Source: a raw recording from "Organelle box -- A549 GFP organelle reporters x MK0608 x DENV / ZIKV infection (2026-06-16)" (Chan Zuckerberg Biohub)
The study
Live A549 human lung adenocarcinoma cells carry one GFP organelle marker and one mCherry virus reporter. Wells combine no infection or infection with MK-0608, a chemical inhibitor of viral genome replication, or DMSO vehicle.

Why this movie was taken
It is one of 16 fields of the Zika virus plus MK-0608 (30 uM) well, in a collection comparing drug and infection arms; it was not chosen for what it shows. Top left: GFP-G3BP1, a stress granule marker (maximum projection, may not span the whole cell depth). Top right: label-free phase, one plane. Bottom left: mCherry pAL17, a ZIKV translocation sensor; from general knowledge, such sensors are anchored in the endoplasmic reticulum and move into the nucleus once cut by the viral protease. Bottom right: merge, GFP green, mCherry magenta. Spinning-disk confocal, 0.353 µm per pixel, gamma 0.7, fixed contrast; the brightest parts can saturate. Four frames at 0, 6, 12 and 18 h after the first; filming began a few hours after virus addition, exact delay and dose not given; time of drug addition not stated. Cells can move, divide or detach unseen between frames. No bleaching, drift or focus correction.

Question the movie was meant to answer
In Zika-exposed cells given MK-0608, do the distributions of G3BP1 and the virus sensor change over 18 h, and in which cells?

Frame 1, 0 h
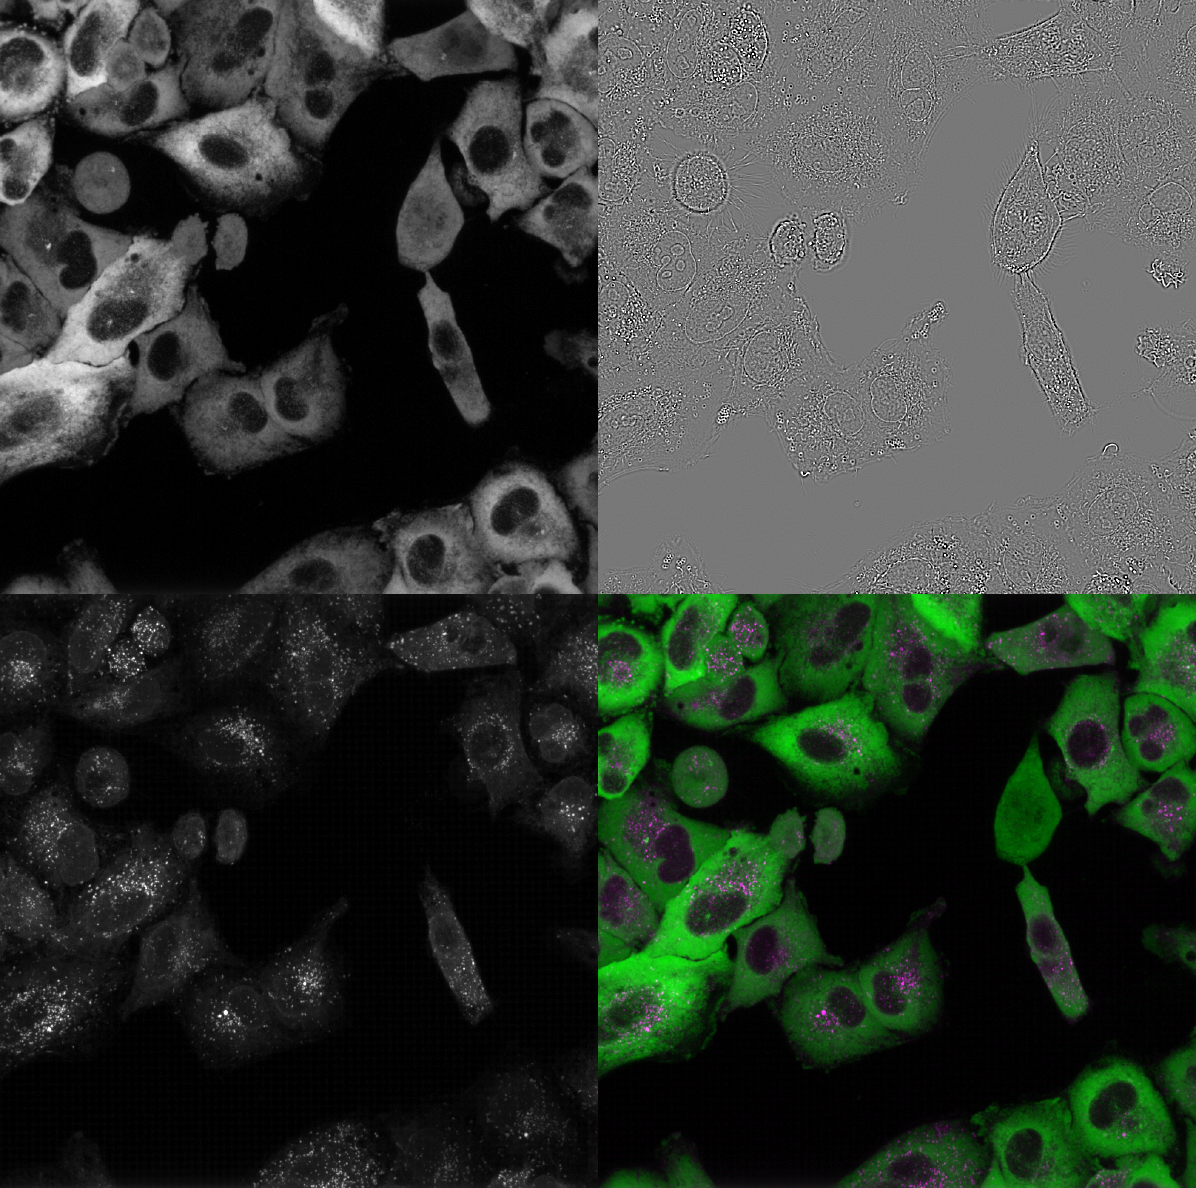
These A549 lung epithelial cells carry two reporters on Zika's path through the cytoplasm. G3BP1 is an RNA-binding protein that normally stays dissolved in the cytoplasm. When stress stalls translation, for instance after double-stranded RNA activates PKR, it condenses with untranslated mRNA into stress granules, although flaviviruses often suppress this. Zika replicates on ER membranes, where its NS2B-NS3 protease should cut the sensor and free mCherry to enter the nucleus. MK-0608, a nucleoside analogue, should block viral RNA synthesis and so limit both protease and stress signals.

The cells now look largely unstressed: G3BP1 is smooth through the cytoplasm and excluded from interphase nuclei. Several cells hold a tiny speck or two beside the nucleus, but uninfected wells show the same specks, so they are not a stress response. Expression varies widely between cells. The sensor is brightest in perinuclear puncta, possibly mCherry accumulated in lysosomes; a fainter haze with rims around nuclei suggests that some sits in the ER and nuclear envelope. The faint nuclear signal matches uninfected wells at this time, so it is baseline, not cleavage. The teardrop-shaped cell has almost no sensor and cannot report infection.

The population is dividing. A round cell held by retraction fibres, with G3BP1 throughout and no nuclear exclusion, is probably in mitosis; the teardrop cell also lacks nuclear exclusion and may be entering it. A pair of small, round neighbours at the edge of the gap has probably just divided. Nothing here shows which cells are infected.

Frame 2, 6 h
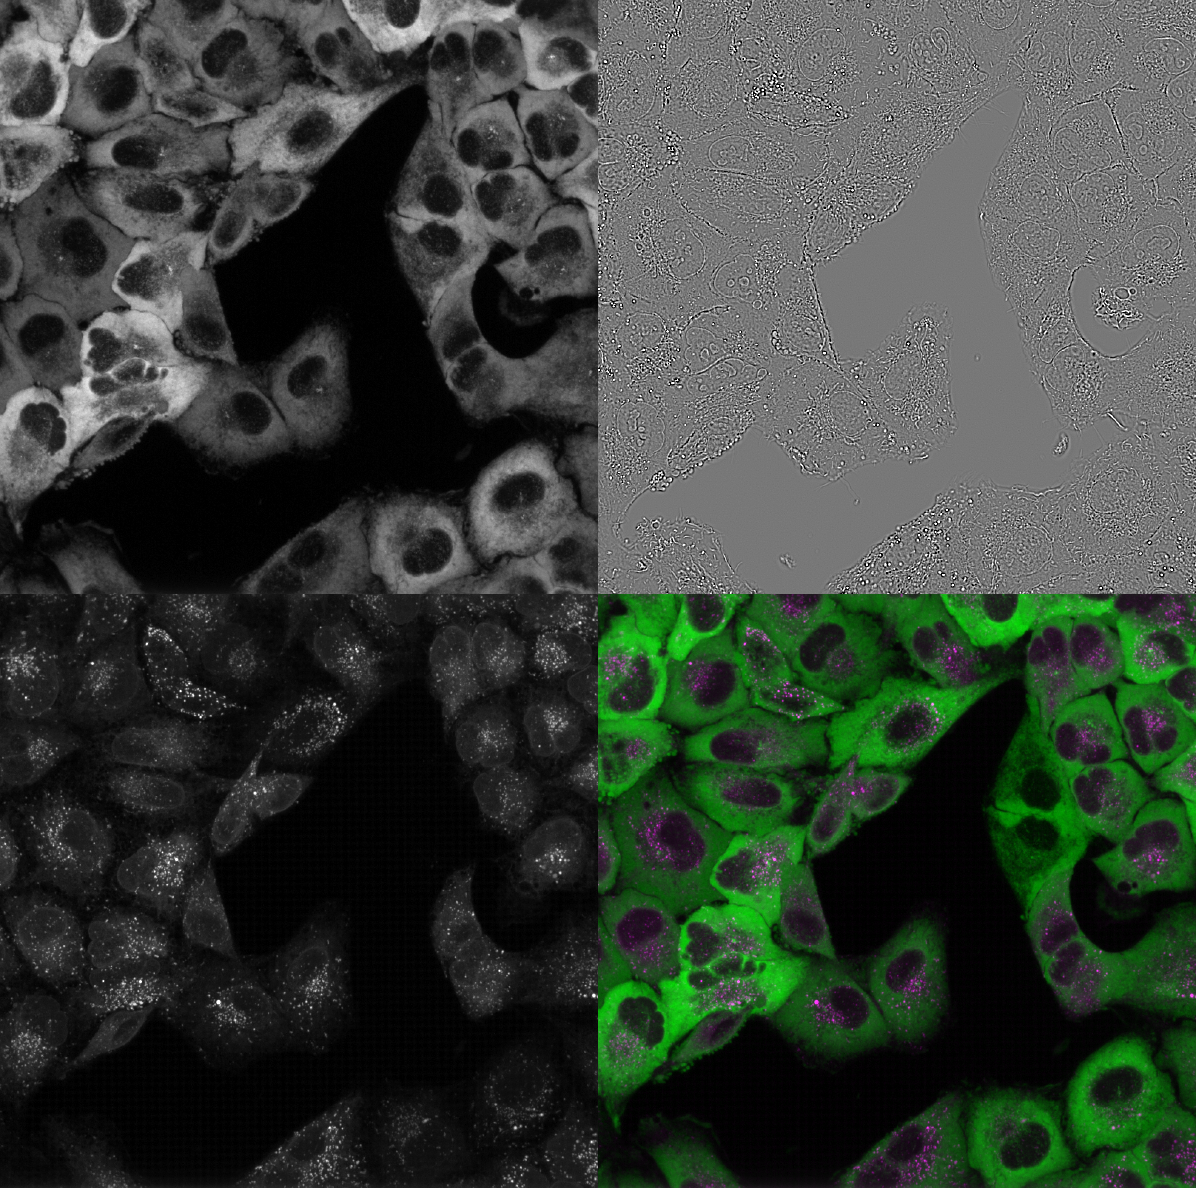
The population is dividing and spreading rather than showing an obvious antiviral response. Cells have moved into much of the open space, and the round cell is gone, probably having divided or moved between frames. Two adjoining cells with almost no sensor now sit near where the teardrop cell was. They are probably its daughters, since both share its lack of sensor, and neither can report infection. At the gap edge, two slim adjoining cells with strong diffuse sensor are probably the small round pair, now flattened.

G3BP1 remains mostly smooth and cytoplasmic, with only the sparse small specks that uninfected cells also carry, so there is no stress granule assembly. The sensor is still mainly perinuclear puncta, and its faint nuclear haze stays close to baseline, giving no clear sign of protease cleavage. This cannot yet be credited to MK-0608: a Zika-infected field given only vehicle is also little changed at this time, so infection is probably still too early to read.

A cluster with high G3BP1 near the left edge now shows lobed, fragmented-looking nuclear spaces, one with small satellites like micronuclei. Faulty mitosis is a plausible cause. Neither virus nor drug is needed, because similarly lobed nuclei are common in uninfected, vehicle-treated cells.

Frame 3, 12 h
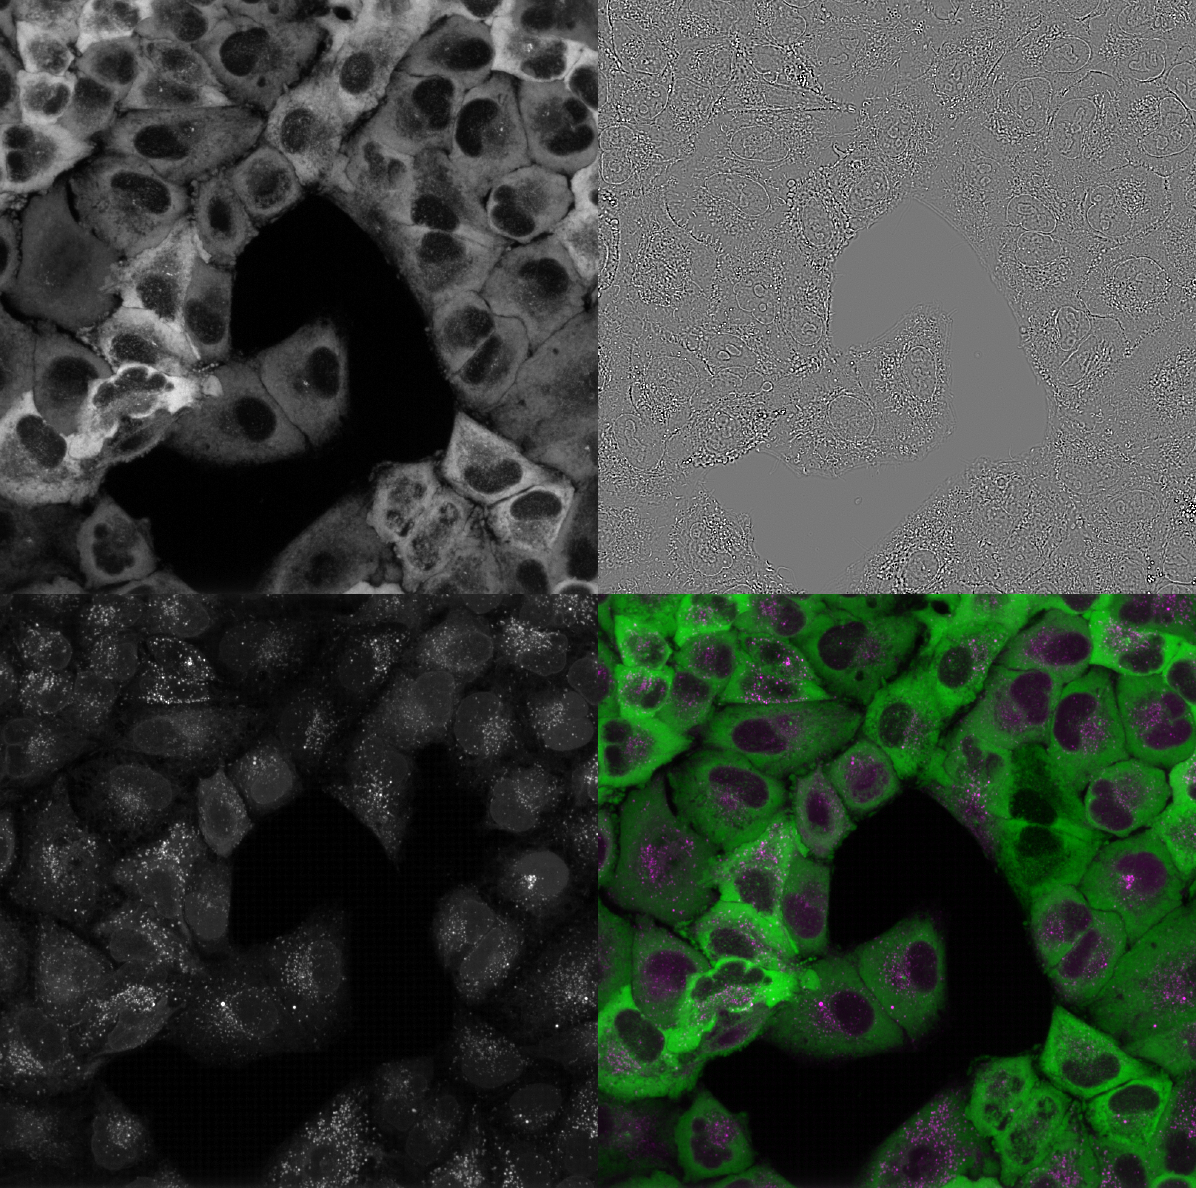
The epithelial sheet keeps growing and closing its gaps, which suggests a largely healthy population at 12 h. Cells have sealed the small opening at the right and narrowed the central one. Two adjoining cells with high G3BP1 at the lower right are probably daughters of the single high-expressing cell seen there before. Beside them, a cluster of small cells with irregular nuclear spaces and mottled G3BP1 may have just divided. In a broad, flat cell at the left, G3BP1 now fills the former nuclear area, probably because the nuclear envelope broke down at mitotic entry.

G3BP1 remains smooth elsewhere, with no spread of stress granules. The sensor stays mainly in perinuclear puncta; several nuclei show a distinct haze, but it is too faint and too close to baseline to establish protease cleavage. The sensor-poor pair remains uninformative. The high-G3BP1 cell with the fragmented nucleus is now more compact and ragged, possibly stressed, but without a sensor change that would implicate Zika.

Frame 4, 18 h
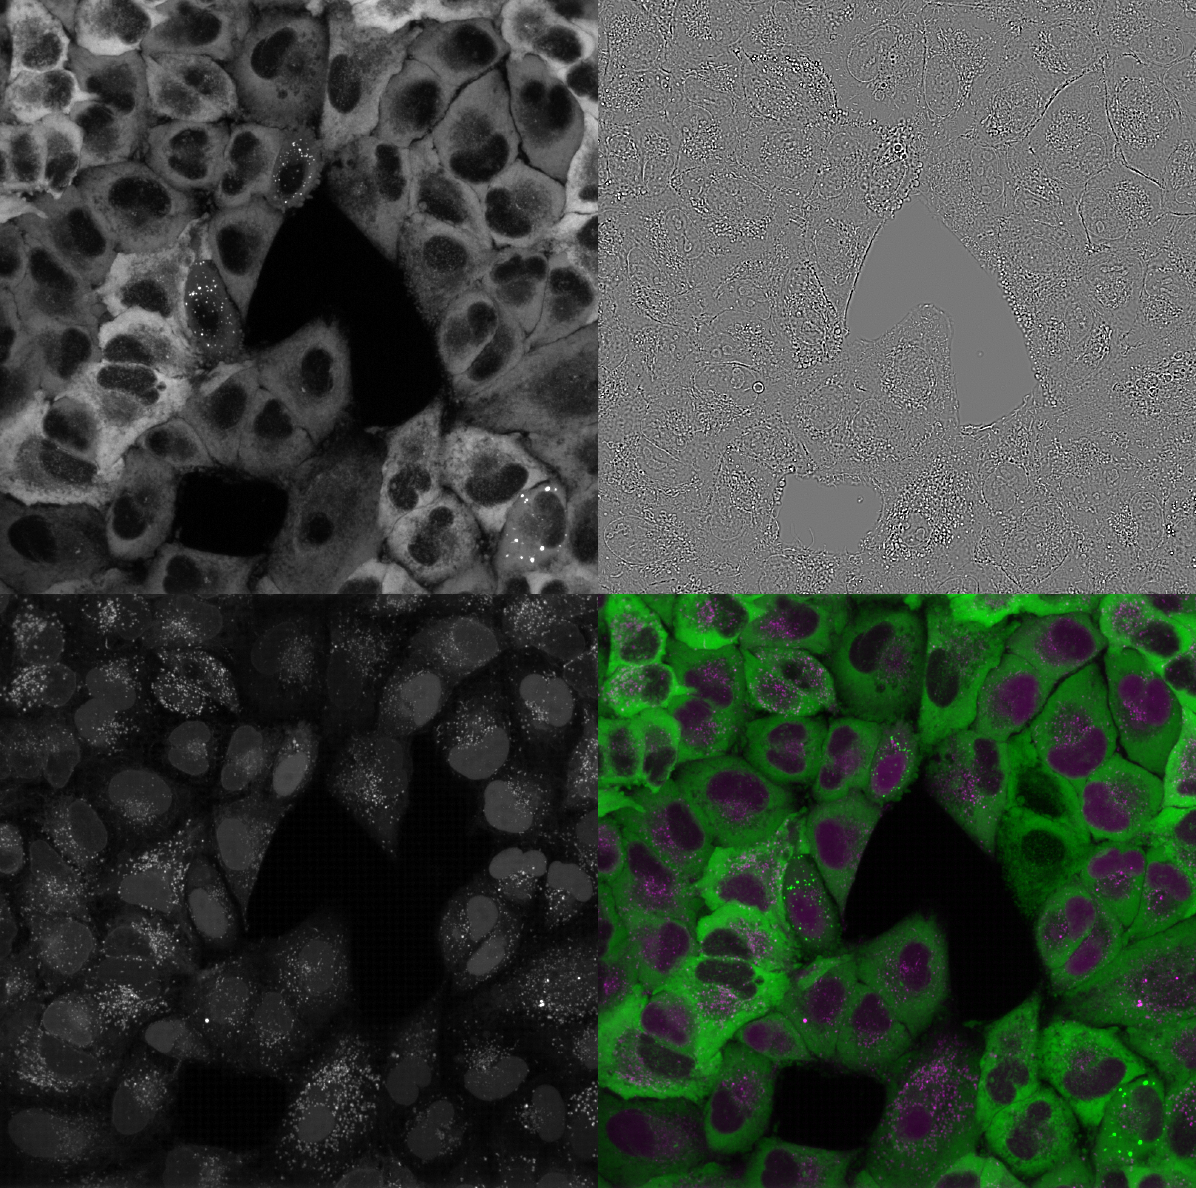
Stress granules have now assembled, but in only three cells: one at the apex of the central gap, one along its left edge and one at the lower right. Granules hold only part of the G3BP1, roughly 15% of it in the two gap-edge cells and less at the lower right, so most stays dissolved. The apex cell is probably one of the two compact cells with strong diffuse sensor at 12 h; the left-edge cell matches the smooth cell there, and the lower-right cell one of the two high-G3BP1 daughters. Its neighbouring probable sister stays smooth.

Nuclear sensor has risen across many cells, although puncta persist. About 40% of measurable nuclei now exceed the usual uninfected range, against about 14% at 12 h. Uninfected fields, with or without MK-0608, show no such rise, whereas a Zika field given vehicle had crossed further by 12 h and already had granules in many cells. Viral protease cleavage is therefore the likely cause, with MK-0608 delaying or weakening infection rather than fully blocking it.

All three granule cells have sensor enriched in the nucleus about two- to threefold. The lower-right nucleus looks dim only because that cell carries little sensor. Most cells with nuclear sensor, including the smooth sister, lack granules, so the sensor signal alone does not predict assembly; viral suppression or differences in PKR activation could explain this. The sensor-poor pair remains uninformative.

The sheet continues closing its gaps. Two cells with interphase nuclei occupy the site of the flat mitotic cell, which probably divided, and the ragged high-G3BP1 cell has probably re-flattened, keeping its lobed nucleus and small satellite.

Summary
G3BP1 reports translational stress: when translation stalls, it leaves the dissolved cytoplasmic pool and condenses with mRNA. The sensor should report viral protease activity by releasing mCherry to nuclei, while MK-0608 should limit the viral RNA synthesis behind both signals. At 0 h, most A549 cells had smooth cytoplasmic G3BP1, sensor puncta around the nucleus and faint nuclear sensor no stronger than in uninfected cells. By 6 h the cells had spread and rearranged, with probable divisions, and neither reporter had clearly changed; a vehicle-treated Zika field was equally quiet. At 12 h the sheet had narrowed its gaps and both reporters stayed near baseline, while the vehicle field had turned: many nuclei carried sensor and many cells had granules. By 18 h the treated cells had begun to follow, with nuclear sensor raised in many cells and bright G3BP1 granules in three. The sheet kept dividing and closing, so there was no widespread collapse.

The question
Yes, late and in a subset of cells. G3BP1 changes clearly in three cells, two beside the central gap and one at the lower right, visible only at 18 h; elsewhere it stays largely diffuse. Sensor changes more broadly: about 40% of measurable nuclei exceed the usual uninfected range at 18 h, against about 14% at 12 h, while puncta persist. All three granule cells have sensor enriched in the nucleus, but most cells with nuclear sensor lack granules. The sensor-poor pair cannot report. Three uninfected fields, two with MK-0608, showed neither the rise nor granules, so the drug alone does not explain them and infection probably does. The vehicle-treated Zika field reached over 70% by 12 h, so MK-0608 probably delayed or reduced infection without abolishing it; a second field of the treated well behaved like this one. This rests on few fields and one well per condition, and no independent stain shows which cells are infected.

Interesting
1. The granules differ between cells: the gap-edge cells carry many small foci, the lower-right cell fewer, mostly larger ones, while its probable sister has none. They could reflect different ages, different stresses or how much G3BP1 each cell makes. The difference is fairly clear; its cause is not. Imaging every few minutes, then staining double-stranded RNA, phospho-eIF2α and poly(A) RNA, would test this.

2. Nuclear sensor rises in many cells within one interval, with few granules. Zika limits granules in other work, where only about 10% of infected cells had them at 24 h [PMC6613768], yet the vehicle field here has many. The scarcity here may therefore mean early or weak infection, with cleavage detectable before stress is. I am confident of the rise and fairly confident that it is viral. A cleavage-resistant sensor, longer filming and an arsenite challenge would test this.

3. MK-0608 appears to leak. In Vero cells the same compound halved Zika readouts at about 1 to 20 µM depending on assay, and lost potency when added later than about 10 h after infection [PMC4862633]. Incomplete inhibition at 30 µM or late addition could explain the delayed signal; the time of addition here is not given. A dose series with known addition times and viral RNA measurement would separate these.

4. Many nuclei are lobed or indented, already at 0 h, and equally so in uninfected, vehicle-treated cells. That argues against virus or drug as the main cause and leaves A549 chromosomal instability, faulty division or reporter expression. DNA and lamin labelling, with continuous tracking in parental and reporter cells, would help.

